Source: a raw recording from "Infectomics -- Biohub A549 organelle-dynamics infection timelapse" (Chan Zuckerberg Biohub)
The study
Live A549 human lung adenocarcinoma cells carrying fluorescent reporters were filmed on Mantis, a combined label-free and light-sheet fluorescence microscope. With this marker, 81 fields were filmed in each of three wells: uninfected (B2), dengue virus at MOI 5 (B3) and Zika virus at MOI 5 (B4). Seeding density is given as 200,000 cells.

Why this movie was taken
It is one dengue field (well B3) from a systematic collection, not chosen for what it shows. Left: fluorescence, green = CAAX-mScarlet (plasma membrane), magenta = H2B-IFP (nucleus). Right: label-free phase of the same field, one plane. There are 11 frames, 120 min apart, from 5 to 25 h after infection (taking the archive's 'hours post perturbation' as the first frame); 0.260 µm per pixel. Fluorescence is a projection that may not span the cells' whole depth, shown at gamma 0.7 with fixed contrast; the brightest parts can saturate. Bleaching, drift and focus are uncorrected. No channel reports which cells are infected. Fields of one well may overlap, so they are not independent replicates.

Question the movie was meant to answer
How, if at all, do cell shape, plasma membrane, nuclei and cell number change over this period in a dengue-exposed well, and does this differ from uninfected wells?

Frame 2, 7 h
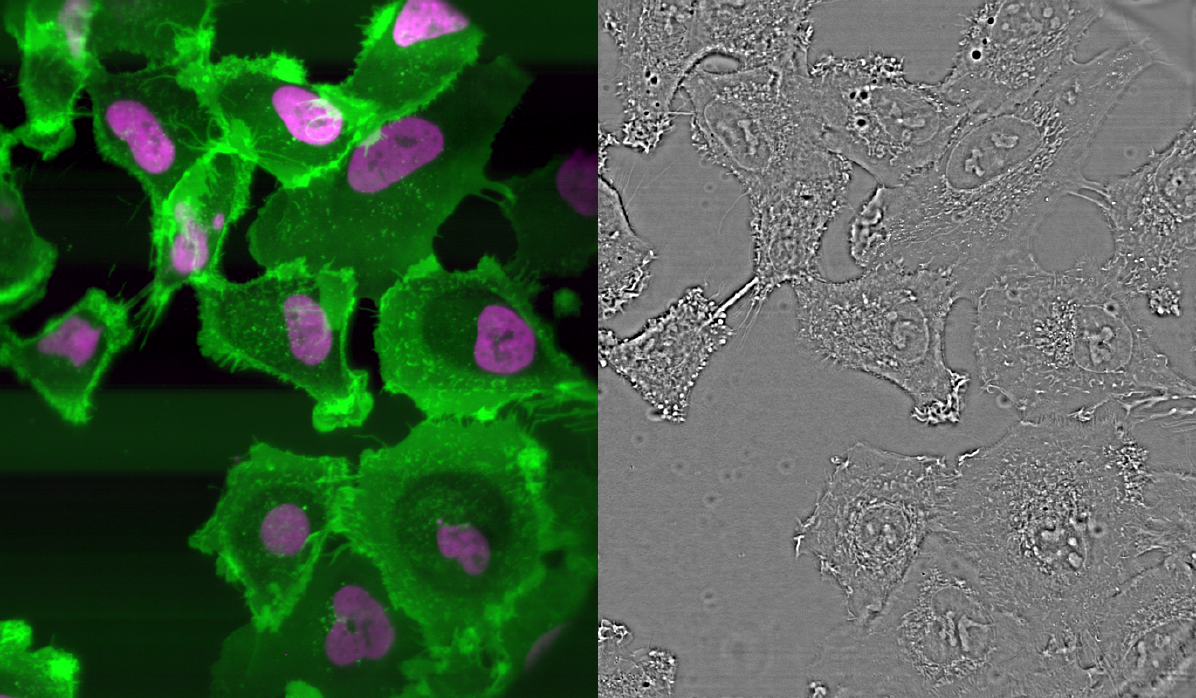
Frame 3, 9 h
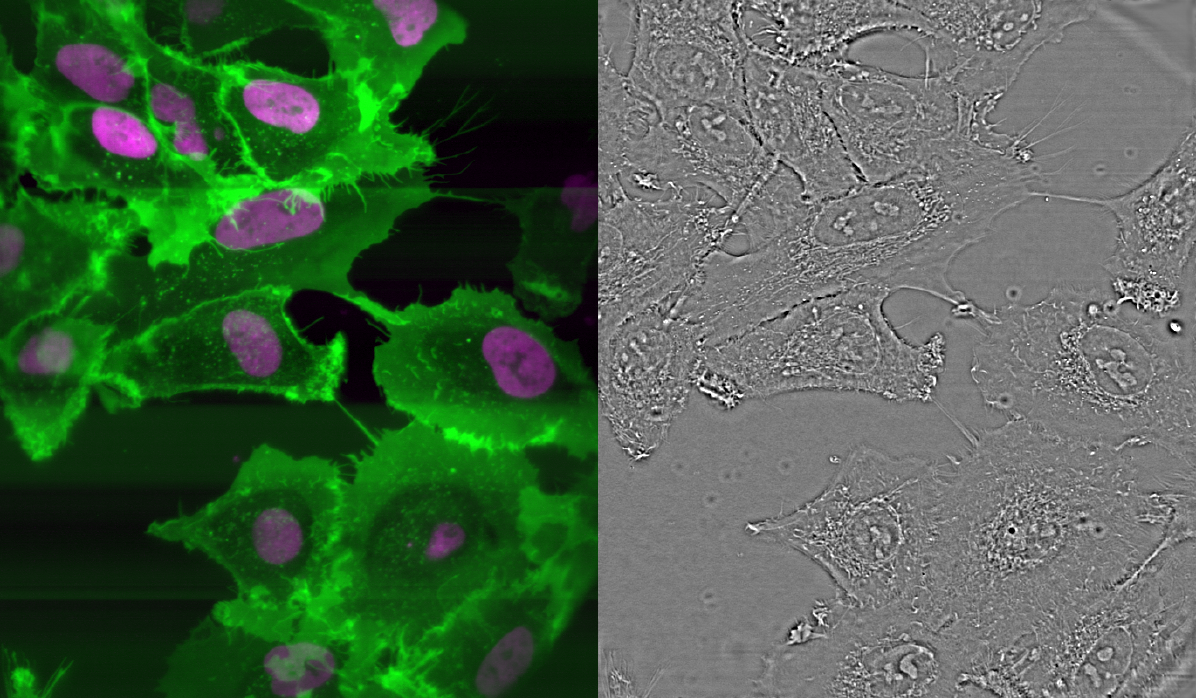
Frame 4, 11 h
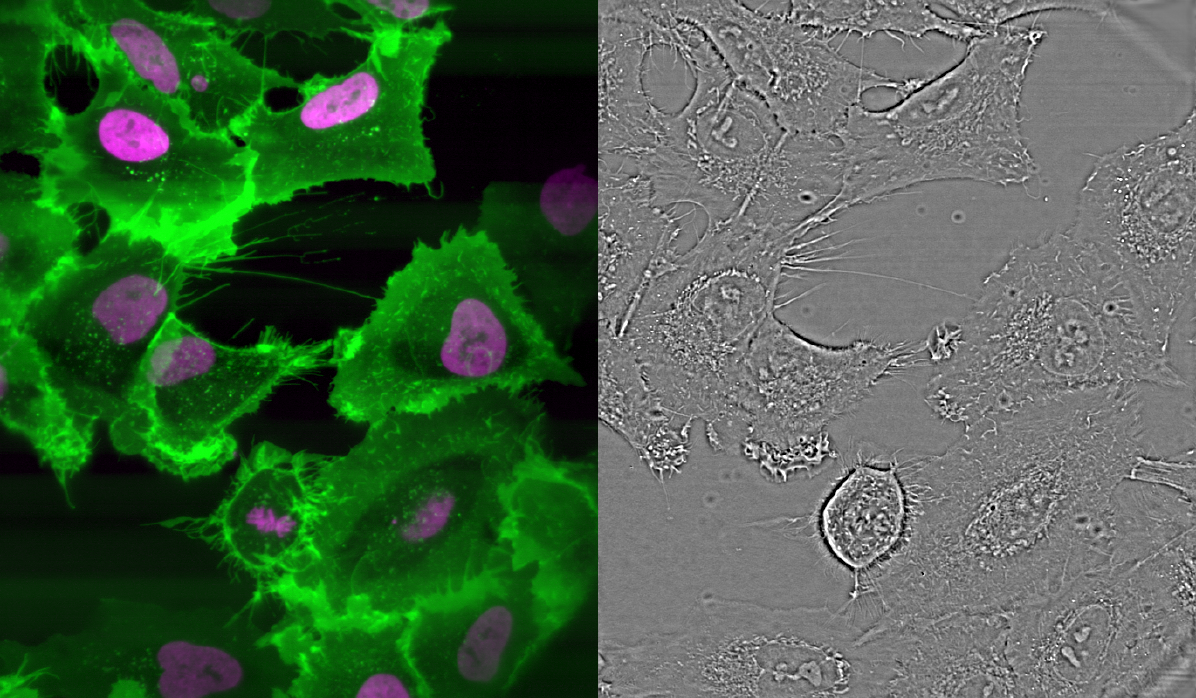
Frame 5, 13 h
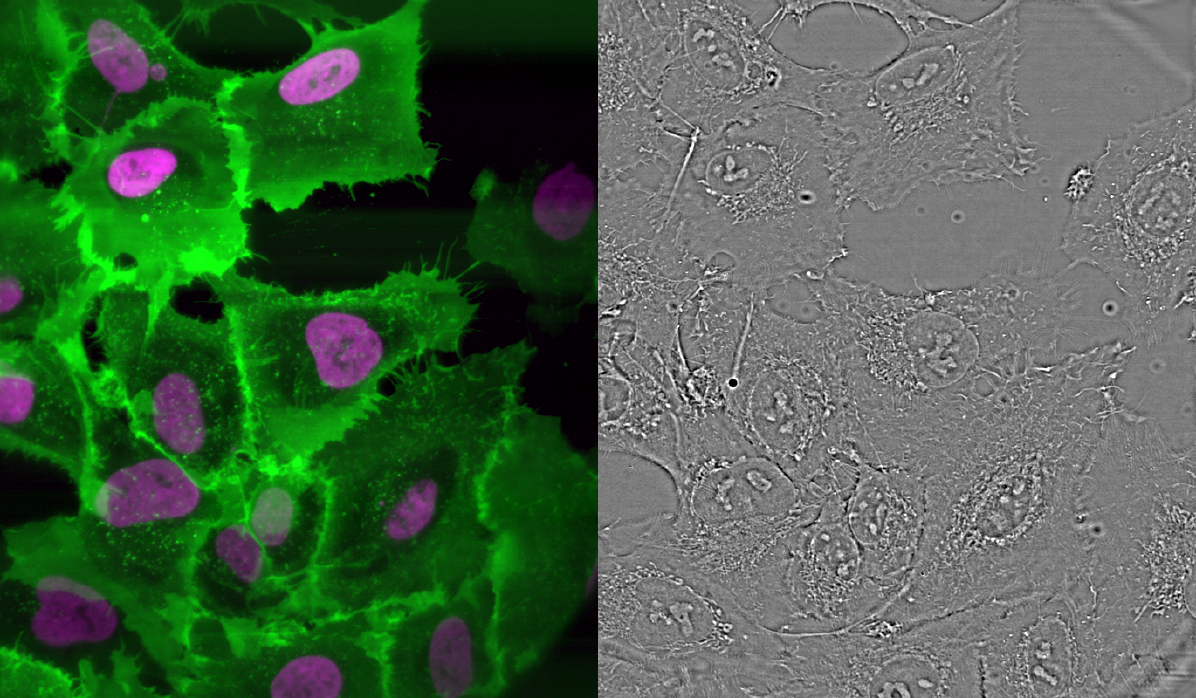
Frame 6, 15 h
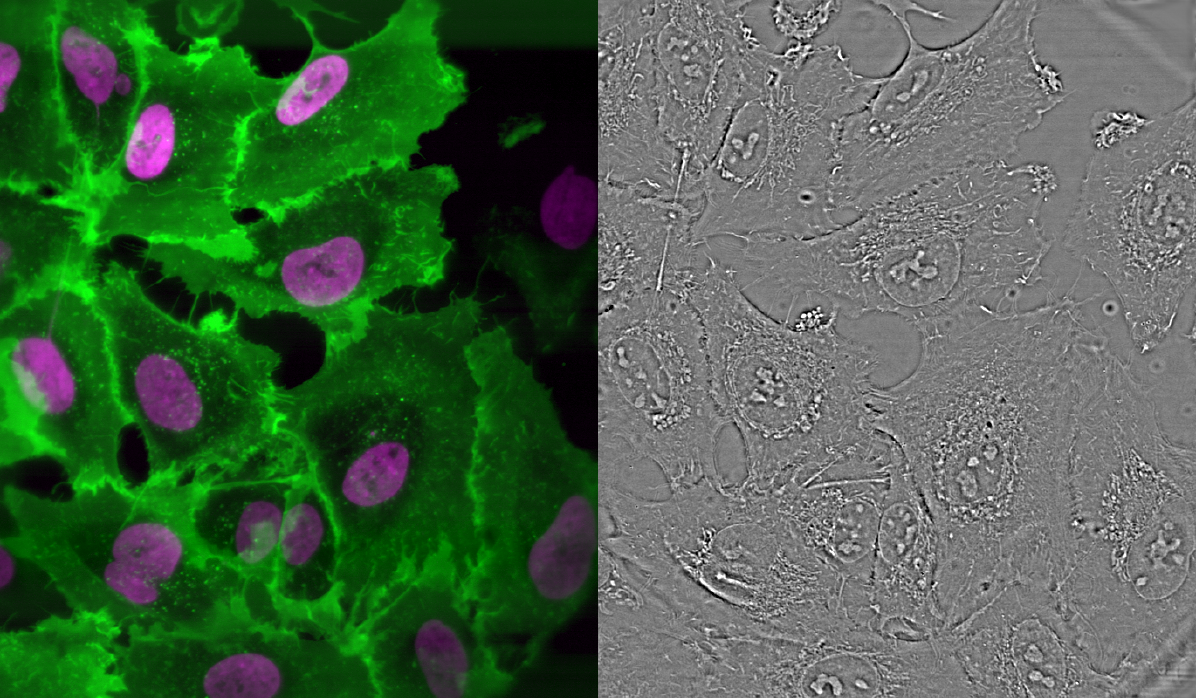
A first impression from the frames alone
Chromatin bridge outlasts division by at least 10 h, breaks, and the two sisters appear to meet different fates. Seen: an H2B-IFP thread joins the daughters at 7 h, can be followed end to end at 17 h, and is reduced to stubs at 19 h. The micronucleated sister is probably dead by 25 h, while the other is still spread with a smooth nucleus. Known: bridges in other human cells can last for hours and need actomyosin force to break. Inference: unequal damage, namely the micronucleus and the share of broken chromatin, could decide which sister dies about 6-8 h after breakage. One pair cannot separate this from infection or chance.

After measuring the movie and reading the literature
Long-lived DNA bridge; one sister later probably dies
In one pair of sister cells a thin DNA thread seen soon after division was still there ten hours later and then broke; the sister with a stray mini-nucleus later vanished, probably dead, but one pair cannot show why, and long-lived bridges and risky mini-nuclei are already well described.

What cannot be shown comes first: the causal claim needs many bridged and unbridged sister pairs, and the movies I opened contain one complete pair. Cause is untested.

What is seen in that pair: a cell in interphase at 5 h had divided by 7 h, and its daughters were joined by a straight H2B thread. The upper daughter already had a separate chromatin fragment, the later micronucleus. At 17 h a thread again runs between the two nuclei, above both flanks in all but one 10-row block, with a weak middle. Between these times H2B shows no thread at 9 h and only parts at 11-15 h; phase rods in line with the nuclei support continuity, as inference. At 19 h there are stubs; another nucleus hides part of the gap. The lower stub is bent at 21 h and gone at 23 h. A bridge lasting at least 10 h and then breaking is the best reading.

The fates are less sure. The micronucleated sister is flat at 23 h and missing at 25 h, beside a granular body without H2B. A similar H2B-free body in another dengue field shows that missing H2B does not exclude death. Death is probable, 4-8 h after breakage. The other sister probably survives, with a nucleus that is lobed at 23 h rather than simply smooth.

Counts speak against any strong reading. Two other cells in the field die without a visible bridge. By eye and not exhaustively, 2 of 4 micronucleated cells in dengue fields were lost and 1 of 1 uninfected cell lived; that uninfected cell appears in two movies that proved to overlap. In one dengue field the neighbour of a dying micronucleated cell dies too. A second dengue nucleus with a tail dies by 17 h, but its partner is out of view. Infection of single cells is unknown.

The record has no paper. The nearest opened work, PMC7347108, gives induced bridges a median life of about 10 h and breakage by actomyosin force. PMC2851613 reports apoptosis in 30% of micronucleated against 12% of normal-nucleus cells, and PMC7652394 more later abnormalities in the micronucleated line of matched sisters. The fragment precedes breakage, so it belongs to the faulty division. Projection could hide a faint thread or a rounded cell's H2B, but hardly make attached stubs over several frames. What remains is a real, ordinary persistent bridge and one unproven difference in fate, with nothing tying it to dengue.

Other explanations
1) Death unrelated to the bridge (dengue exposure, crowding, light damage): about 55%. For: two other cells without a visible bridge die in the same field, one by 21 h at (405,503), one by 25 h at (193,364); in B_3_001003 the neighbour of the dying micronucleated cell, with no micronucleus seen, also dies by 23 h. Against: infection status unknown. 
2) Unequal sister fate without a bridge: the cell dying at (193,364) may be a product of a division at 15-17 h whose other product survives (about 60% a true pair; inferred across 2 h gaps). A pair from the 11 h mitosis at (269,521) both survive to 25 h. 
3) The sister detached or rounded above the projected depth but alive: about 15%. For: no H2B in the body. Against: granular, not smooth like a mitotic cell. 
4) It left the field: about 5%; flat and inside the field 2 h before; the faint nucleus at the top edge at 25 h is dimmer (59 vs 123) and a similar one was there at 23 h. 
5) The 17 h thread is two broken ends in line, or membrane bleed-through: about 8%; row-wise trace is against, its weak middle is for.

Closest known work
Nearest: PMC7347108 (opened at passages): live imaging of induced chromosome bridges in human cells; median lifetime about 10 h after mitosis; stretched by motility, broken by actomyosin force, leaving stubs. Same: persistence, stretching, breakage, stubs. Differs: no virus, other cells; micronuclei not an immediate result of breakage, consistent with the early fragment here. 
PMC2851613 (opened at passages): HeLa H2B-GFP time-lapse in hydroxyurea; apoptosis in 16/53 micronucleated vs 38/321 normal-nucleus cells. Same: micronucleated cells die more. Differs: replication stress, not sisters of one bridged division. 
PMC7652394 (opened at passages): sister-chromatid fusion; matched sisters, one with a micronucleus: more later abnormalities, death included, in the micronucleated line (0.271). Closest to the unequal-sister idea; no per-pair breakage timing in the passages read. 
PMC10131833, PMC11446916: abstracts only. 
Left as new: only one anecdote in a dengue-exposed A549 well; no search result linked dengue to chromatin bridges.

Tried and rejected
Tests the causal claim needs and that cannot be run here: fates of many bridged against unbridged sister pairs, scored blind (only 1 complete pair); infection state per cell; envelope rupture or DNA-damage readout; finer time steps; bridge frequency in dengue versus uninfected wells (too few events, overlapping controls). 
The minimum-cost tracer failed where nuclei lay in the way; replaced by on-path versus flank comparison. The ridge detector found thread or stubs at 7, 13, 15, 17 and 19 h but missed the 21 h stub and short tails, so its finding no thread over 10.1 um elsewhere is weak. A texture search for dead bodies also picked up live ruffles and was not used for counts. The uninfected field B_2_001008 at 7 h, which I first read as a short bridge, looks more like one necked nucleus that keeps a bud and a micronucleus. Drift rejected: a small speck near (237,455) shifts only a few pixels. 
Artefact check: projection could hide a faint thread or a rounded cell's H2B, and could lay two ends in line; it is an unlikely source of the attached stubs seen over several frames. Gamma display was inverted for intensities; no averaging over time is involved.

